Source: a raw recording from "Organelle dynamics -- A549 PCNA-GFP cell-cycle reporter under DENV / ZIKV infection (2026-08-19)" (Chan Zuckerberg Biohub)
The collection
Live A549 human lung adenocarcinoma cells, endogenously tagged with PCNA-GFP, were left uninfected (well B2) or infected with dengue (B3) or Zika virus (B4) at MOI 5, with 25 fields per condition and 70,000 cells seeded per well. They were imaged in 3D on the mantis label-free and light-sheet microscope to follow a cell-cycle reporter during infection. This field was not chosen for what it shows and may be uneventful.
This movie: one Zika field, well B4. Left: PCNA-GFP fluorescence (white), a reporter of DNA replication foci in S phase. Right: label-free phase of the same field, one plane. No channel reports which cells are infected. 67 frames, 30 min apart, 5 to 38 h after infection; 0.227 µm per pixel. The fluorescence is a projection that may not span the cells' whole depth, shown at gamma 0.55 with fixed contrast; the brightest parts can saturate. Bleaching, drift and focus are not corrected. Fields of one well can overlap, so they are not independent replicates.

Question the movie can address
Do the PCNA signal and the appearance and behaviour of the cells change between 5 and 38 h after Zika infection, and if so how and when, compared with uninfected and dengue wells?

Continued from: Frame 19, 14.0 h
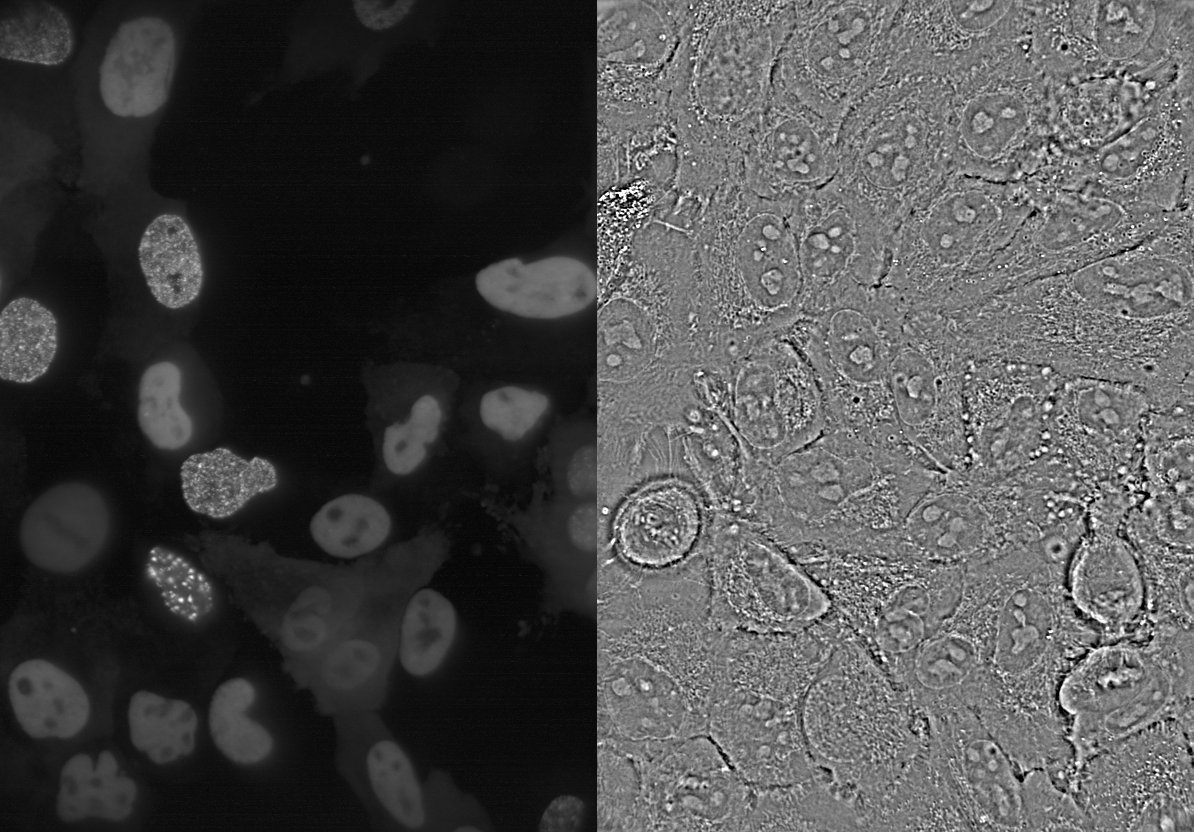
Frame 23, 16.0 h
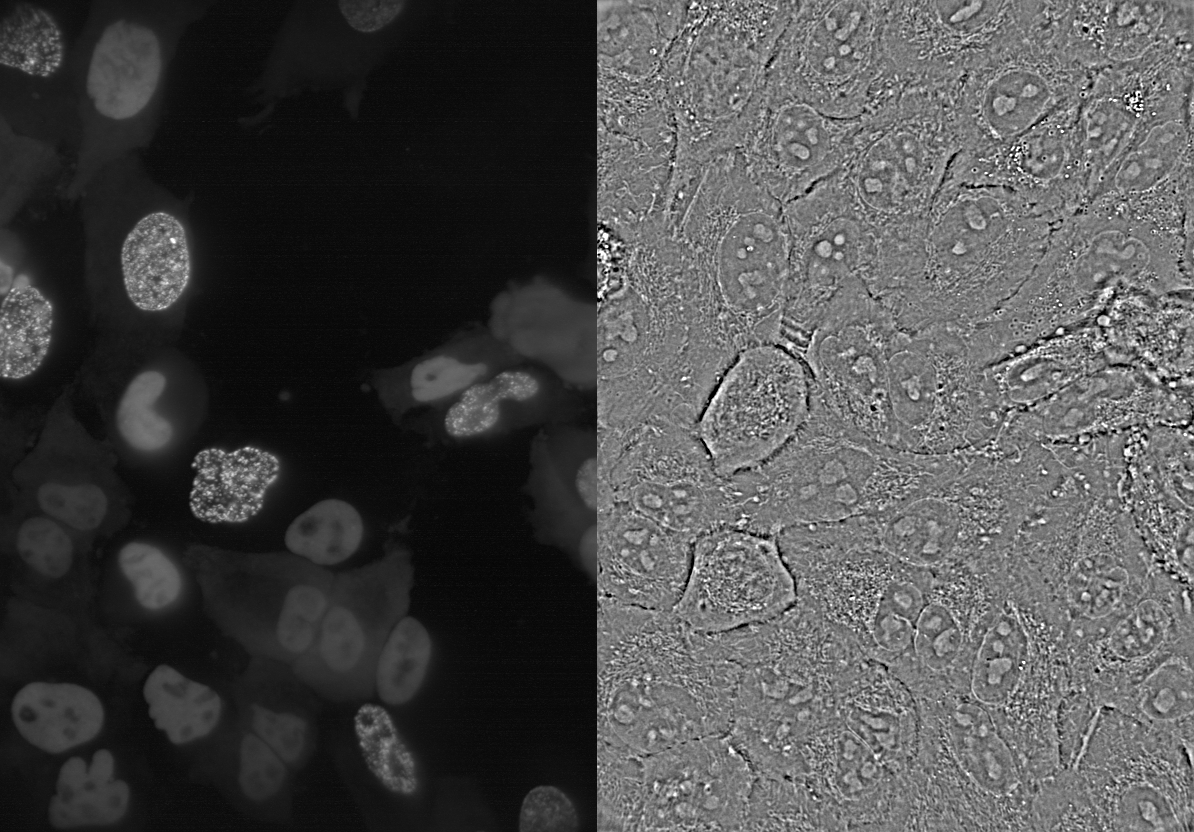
Every control point in the cycle is still being passed, including S-phase entry in visibly deformed nuclei. At the right, a dumbbell-shaped nucleus was smooth through 15.5 h and held PCNA foci by 16 h. An elongated nucleus low in the sheet gained foci by 15 h, now bright clusters, probably from early origins. The brightest late-S nucleus lost most of its foci by 14.5 h, again within one 30-minute step.

The metaphase cell divided by 15 h, and the bean-shaped nucleus's cell by 14.5 h; both pairs now hold dim nuclear PCNA. A large smooth nucleus at the right, intact at 15 h, had dispersed its PCNA by 15.5 h around a PCNA-poor band as its cell rounded; the cell now has an irregular outline, probably dividing. The lagging pair, pressed side by side, imports slowly.

The dumbbell nucleus elongated and constricted within two hours while its cell moved among neighbours, favouring mechanical squeezing over a fixed viral cage there. Two cells with smooth nuclei have contracted at the left, from stress or perhaps before mitosis.

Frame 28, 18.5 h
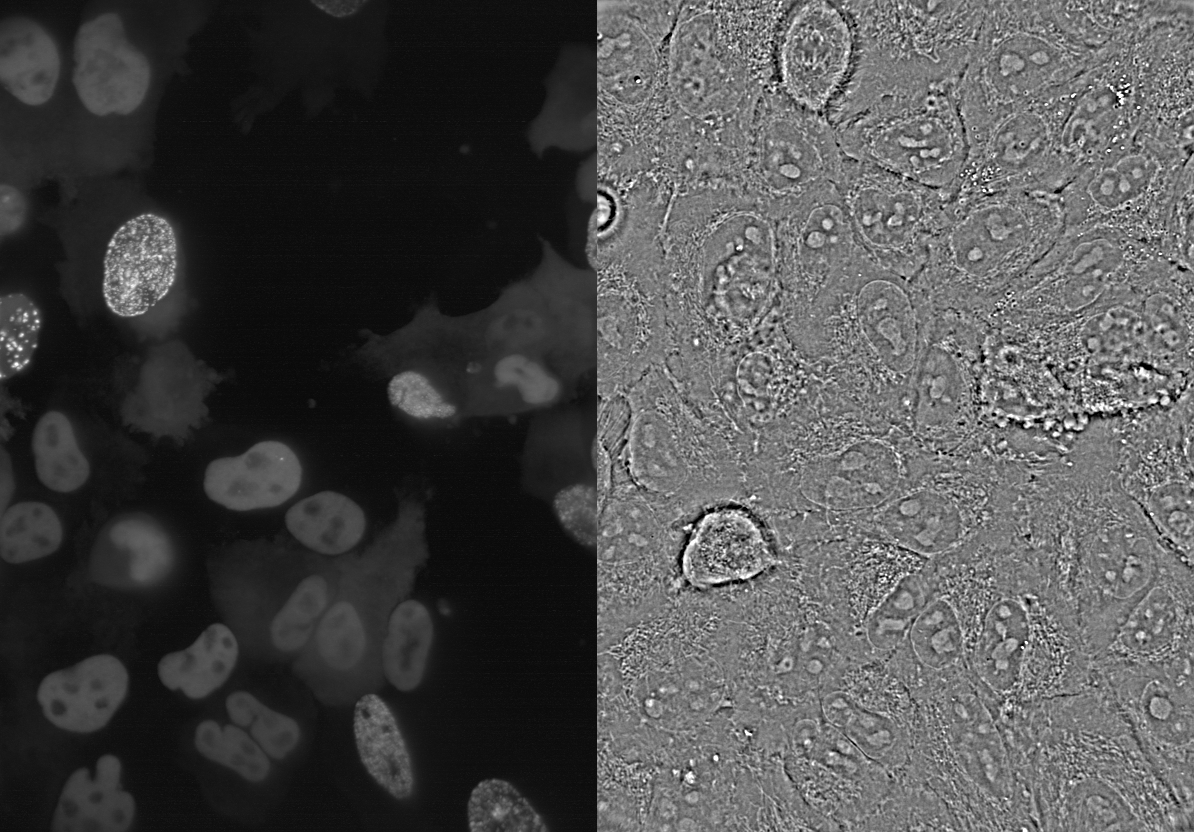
Mitotic entry still works. The upper of the two contracted cells at the left had rounded with dispersed PCNA by 16.5 h and divided by 17 h, about four hours after its foci dissolved, so its contraction was premitotic. A PCNA-dim cell near the top also divided at 17 h. The lower contracted cell has rounded too, yet still holds PCNA in a C-shaped nucleus, so its G2/M transition is slower or it is stressed.

PCNA's return to daughter nuclei varies. About 1.5 h after that division, one new daughter has spread but holds only diffuse PCNA. A daughter of the large right-hand cell, which rounded at 15.5 h, has a nucleus barely brighter than its cytoplasm. In an uninfected field, a pair born at about the same time is similarly diffuse 1.5 h after dividing, so slow import here is not evidence of infection.

S-phase exit stays abrupt in two more nuclei. The central one fired its first origins around 6 h and lost most foci between 17 and 17.5 h, giving an S phase of roughly 11.5 h; it then enlarged and became less lobed, so its deformation was reversible.

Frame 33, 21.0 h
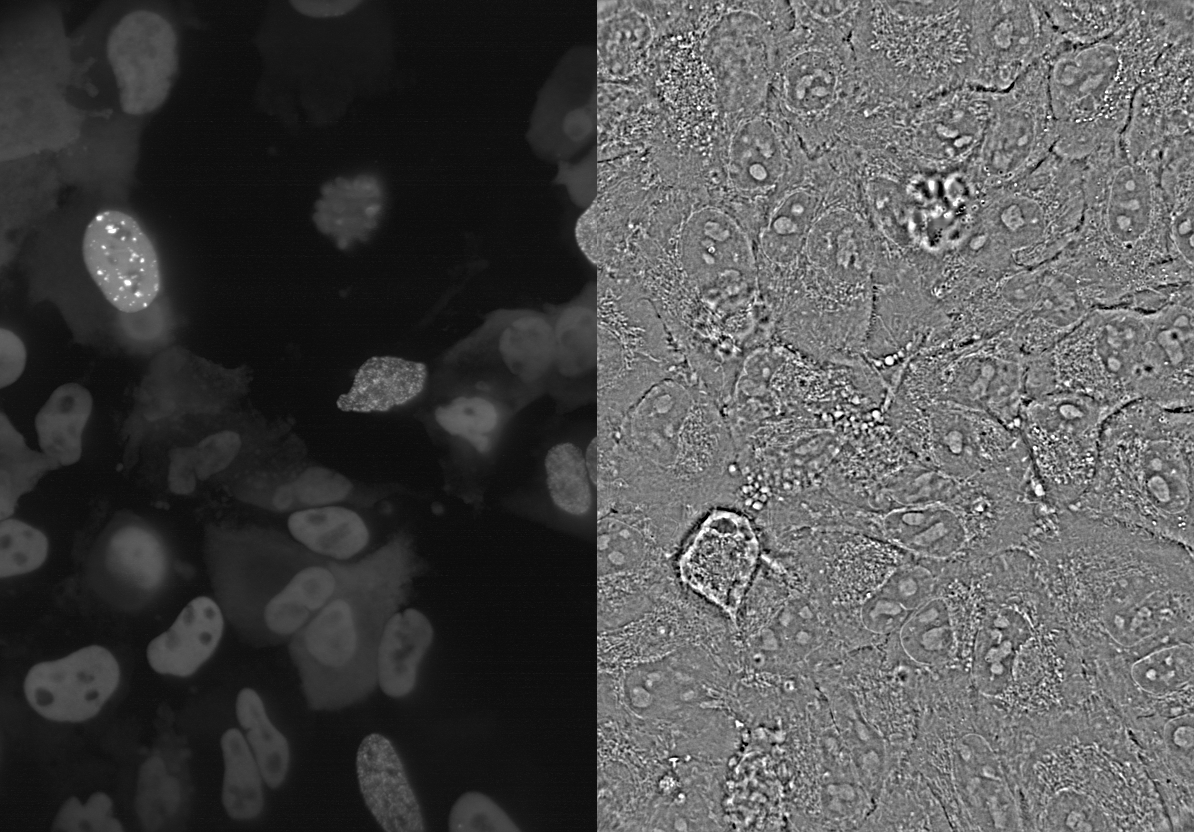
S phase still ends on schedule. In the nucleus near the left edge, which gained its foci at 9 to 9.5 h, PCNA coarsened for two hours; then between 20.5 and 21 h most foci dissolved while the nucleoplasm brightened, as expected if unloaded clamps rejoin the free pool. Its S phase thus lasted about 12 h, much like the central nucleus's.

The central nucleus, which left S phase around 17.5 h, stayed intact until 19.5 h. Its cell had rounded and dispersed PCNA by 20 h, then divided by 20.5 h, implying a G2 of roughly 2.5 h. Faint nuclear PCNA is visible in both daughters by 21 h, so slow import is not general. The older lagging pair keeps cytoplasmic PCNA.

The rounded cell with the C-shaped nucleus neither divides nor disperses its PCNA, making ordinary mitosis unlikely and stress or stalled entry more plausible. At the left margin, a small PCNA-positive cell, rounded since about 16.5 h, broke into refractile blebs by 20 to 20.5 h and was probably the body carried about 55 µm over the sheet by 21 h. That suggests apoptosis and detachment, the first likely death here; its cause is not visible.

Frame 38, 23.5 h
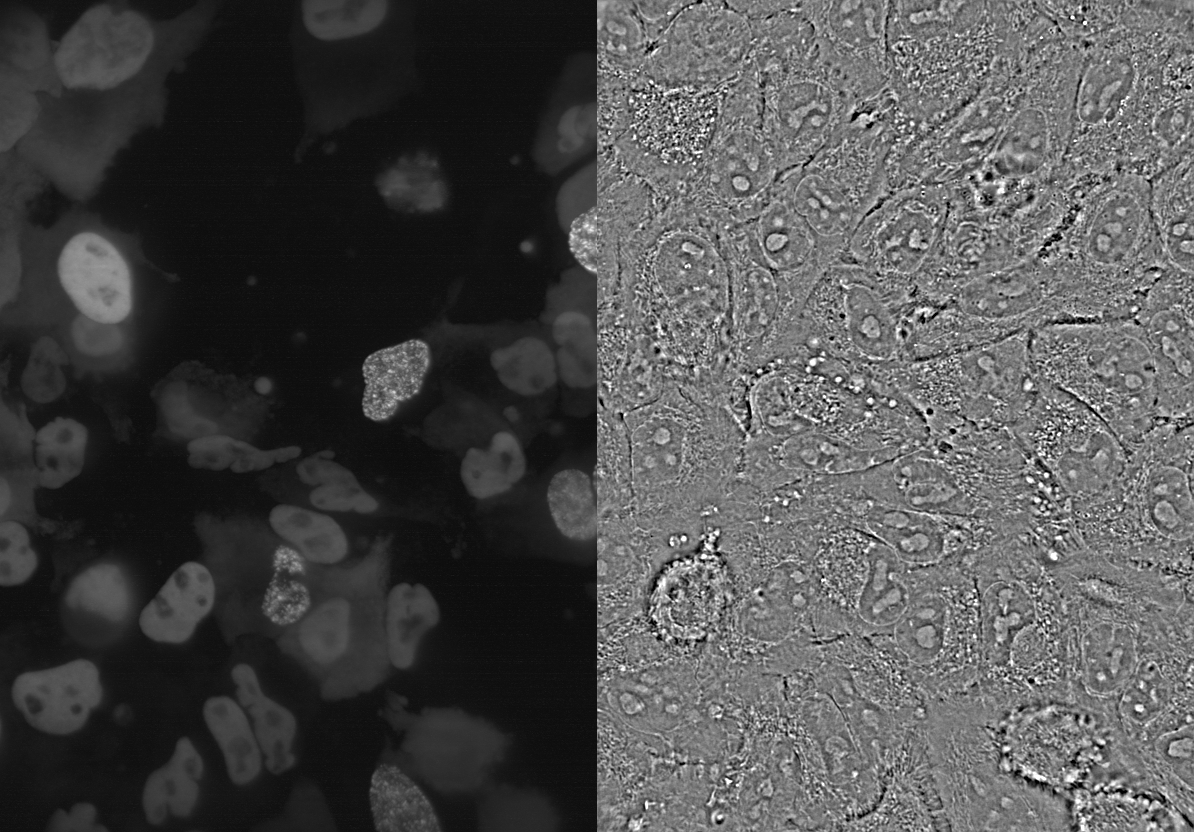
The lagging pair has diverged: one nucleus was smooth at 23 h and filled with PCNA foci by 23.5 h, while its partner stays smooth. Slow import therefore delayed but did not prevent S-phase entry, about 14 h after division. The two cells now differ in cytoplasmic PCNA across a sharp border, so cytokinesis succeeded and each can start replication on its own clock.

Mitosis remains quick. At the lower edge, a nucleus intact at 22 h lost its PCNA boundary by 22.5 h; the cell was round at 23 h and two blebbing daughters at 23.5 h. A PCNA-dim cell produced daughters by 22 h that flattened by 22.5 h.

The left nucleus dropped its remaining bright puncta between 21 and 21.5 h, so its S-phase exit was incomplete at 21 h.

The C-shaped-nucleus cell still neither divides nor respreads. The probable apoptotic body lingers over the sheet, fading. Proliferation still outweighs visible damage.

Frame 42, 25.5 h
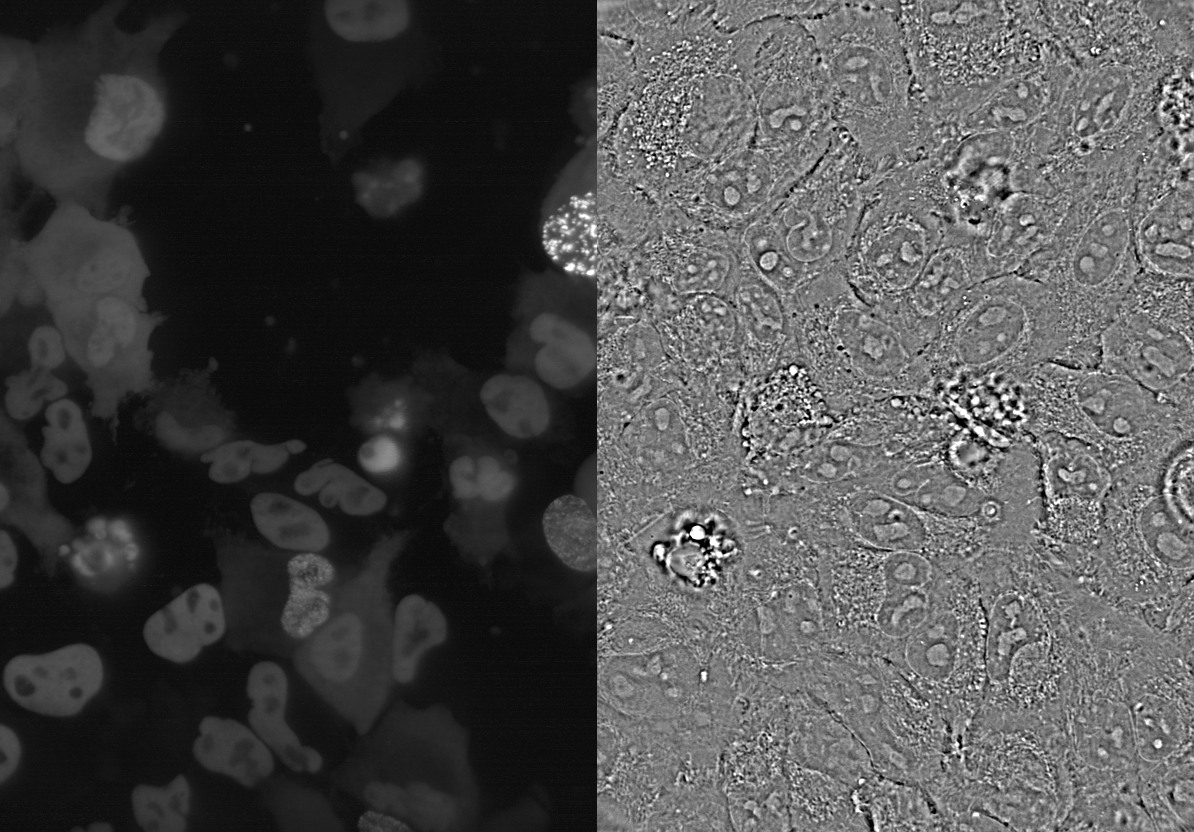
Cell death has now joined proliferation: three PCNA-positive cells appear to undergo apoptosis within two hours. The stalled cell with the C-shaped nucleus narrowed at 24 h, then broke into refractile blebs by 24.5 h, so it was failing rather than slowly entering mitosis. A cell with a lobed nucleus at the upper right margin fragmented by 25 h. More strikingly, the central replicating nucleus, the dumbbell that entered S at 16 h, was intact at 24 h. By 24.5 h it had shrunk into a compact ball, still textured, inside a blebbing cell; by 25.5 h only a condensed body and fragments remained. That cell apparently died directly from S phase, having never reached the coarse late pattern. In other work A549 cells become apoptotic by 48 h at high Zika dose, while RIG-I signalling protects them at low dose (PMC7349056), but replication stress or imaging stress could do the same.

Survivors still cycle. The brightest smooth nucleus at the left, intact at 24 h, dispersed its PCNA by 24.5 h and its cell divided by 25 h, 3.5 to 4 h after leaving S; both daughters already show faint nuclei. A nucleus at the right margin concentrated PCNA into large late-S foci. The replicating cell's partner remains smooth after two hours.

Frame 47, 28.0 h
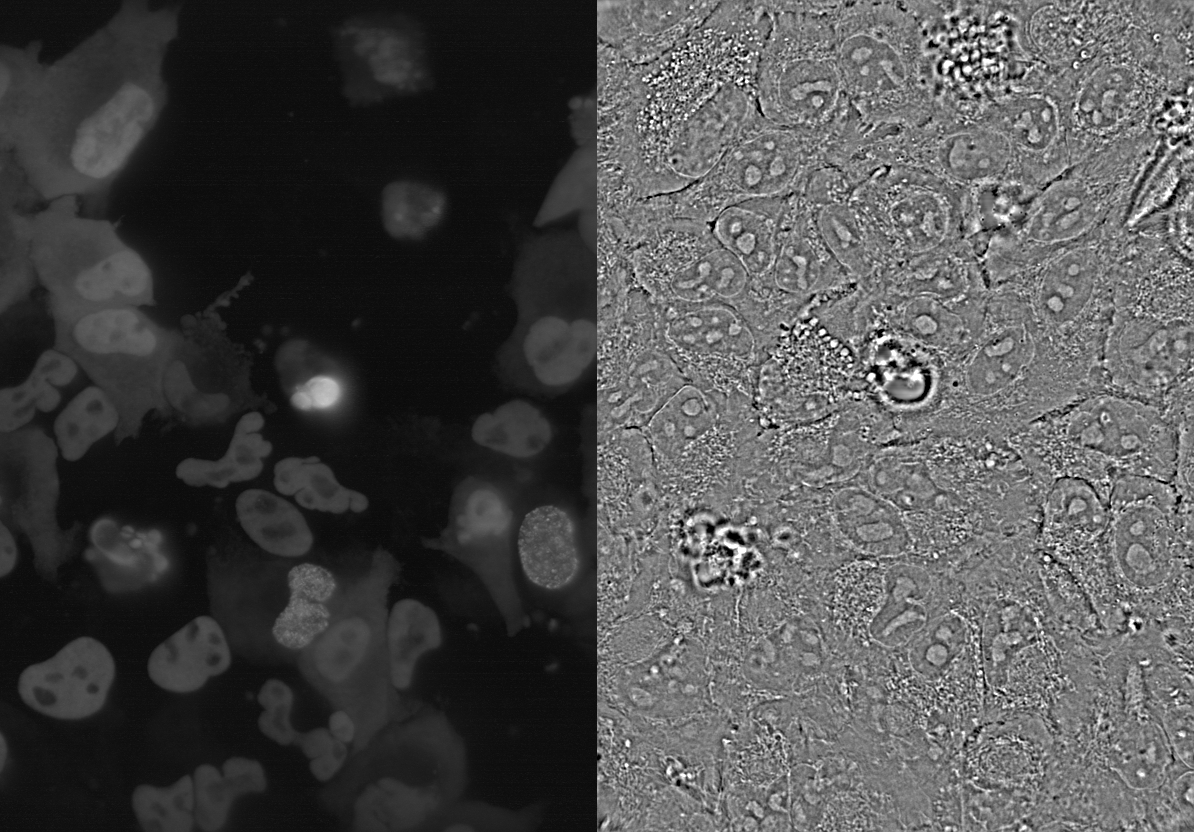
Death takes another non-replicating cell, so it is not confined to S phase. The cell at the top kept a smooth nucleus through 27 h. By 27.5 h it was blebbing around a shrunken nucleus, and by 28 h only granular fragments remained, consistent with apoptosis. In the central dying cell, by contrast, the blebs merged into a rounded remnant around condensed, bright PCNA.

The cycle still runs quickly in survivors. The late-S nucleus at the right margin lost most foci by 26 h and the rest by 26.5 h. It was intact at 27.5 h; by 28 h its cell was angular with diffuse PCNA and no nuclear outline, suggesting mitotic entry about two hours after bulk unloading. The daughters born by 25 h now have clear nuclei but keep much cytoplasmic PCNA, as some uninfected daughters also do. Two nuclei remain in S with fine foci.

A dim, ragged-edged cell in the sheet's centre has accumulated larger refractile vesicles. Zika causes ER-derived vacuolation in other work (PMC6971992), but stress or uptake of debris could look similar.

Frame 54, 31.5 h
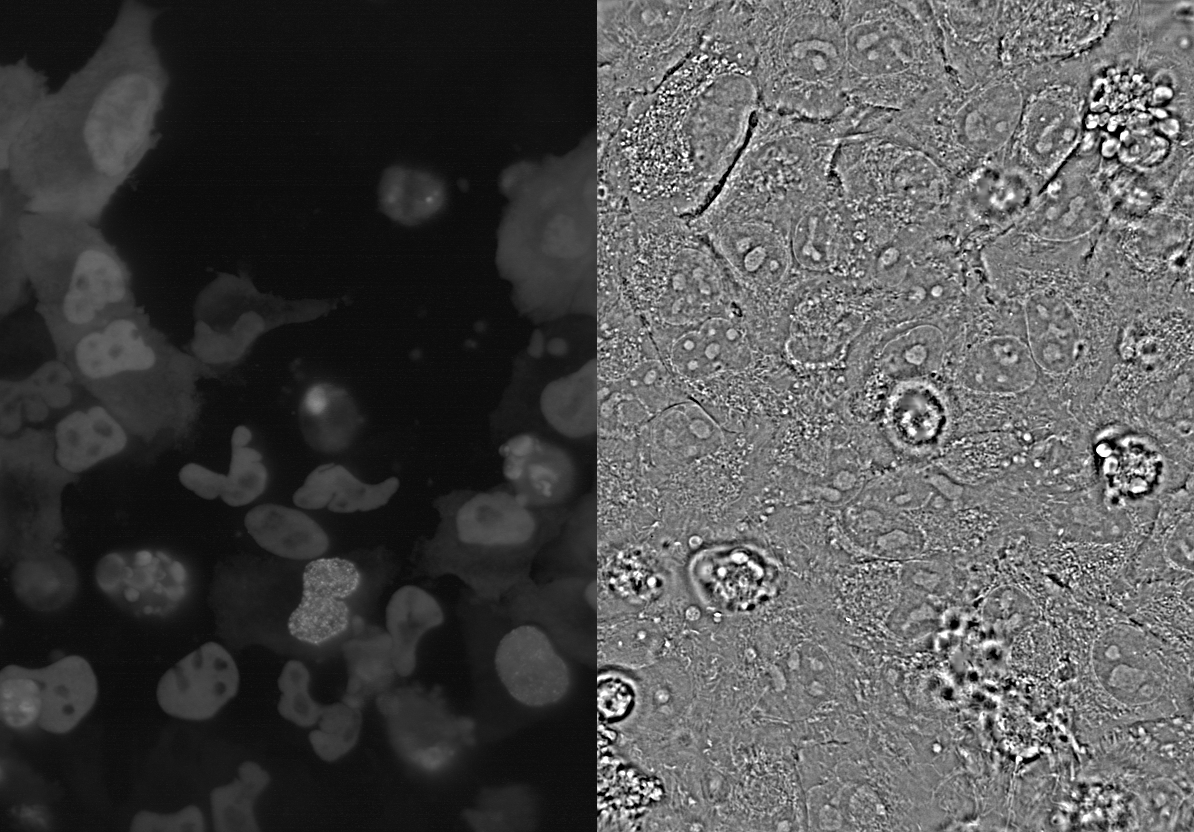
Cell death now outpaces division: at least three PCNA-positive cells appear to become apoptotic, and a PCNA-dim one at the upper right joins them by 31.5 h. The cell beside the bilobed nucleus, its slow-importing sister, was spread at 29 h and blebbing by 29.5 h. A smooth-nucleus cell at the right was intact at 30.5 h, then held condensed PCNA amid blebs by 31 h. The large cell low in the sheet contracted by 31 h and blebbed by 31.5 h. None showed replication foci beforehand, so S phase is not required for death. A dengue field at the same age also holds many blebbing bodies, whereas three uninfected fields hold few, so viral cytotoxicity is the likeliest cause.

One division probably completed: in the cell at the right margin that lost its nuclear outline at 28 h, two faint nuclei had re-formed by 30.5 h within bright, spread cytoplasm.

Replication looks less orderly. In the oval nucleus at the right, foci fade gradually from 29.5 h without passing through the coarse late-S pattern, while the bilobed nucleus's foci stay sharp, so focus is not the reason. It may be leaving S abnormally. The vacuolated central cell contracted, then respread with fewer vesicles. Meanwhile, the central remnant's condensed PCNA fades, probably through leakage or degradation.

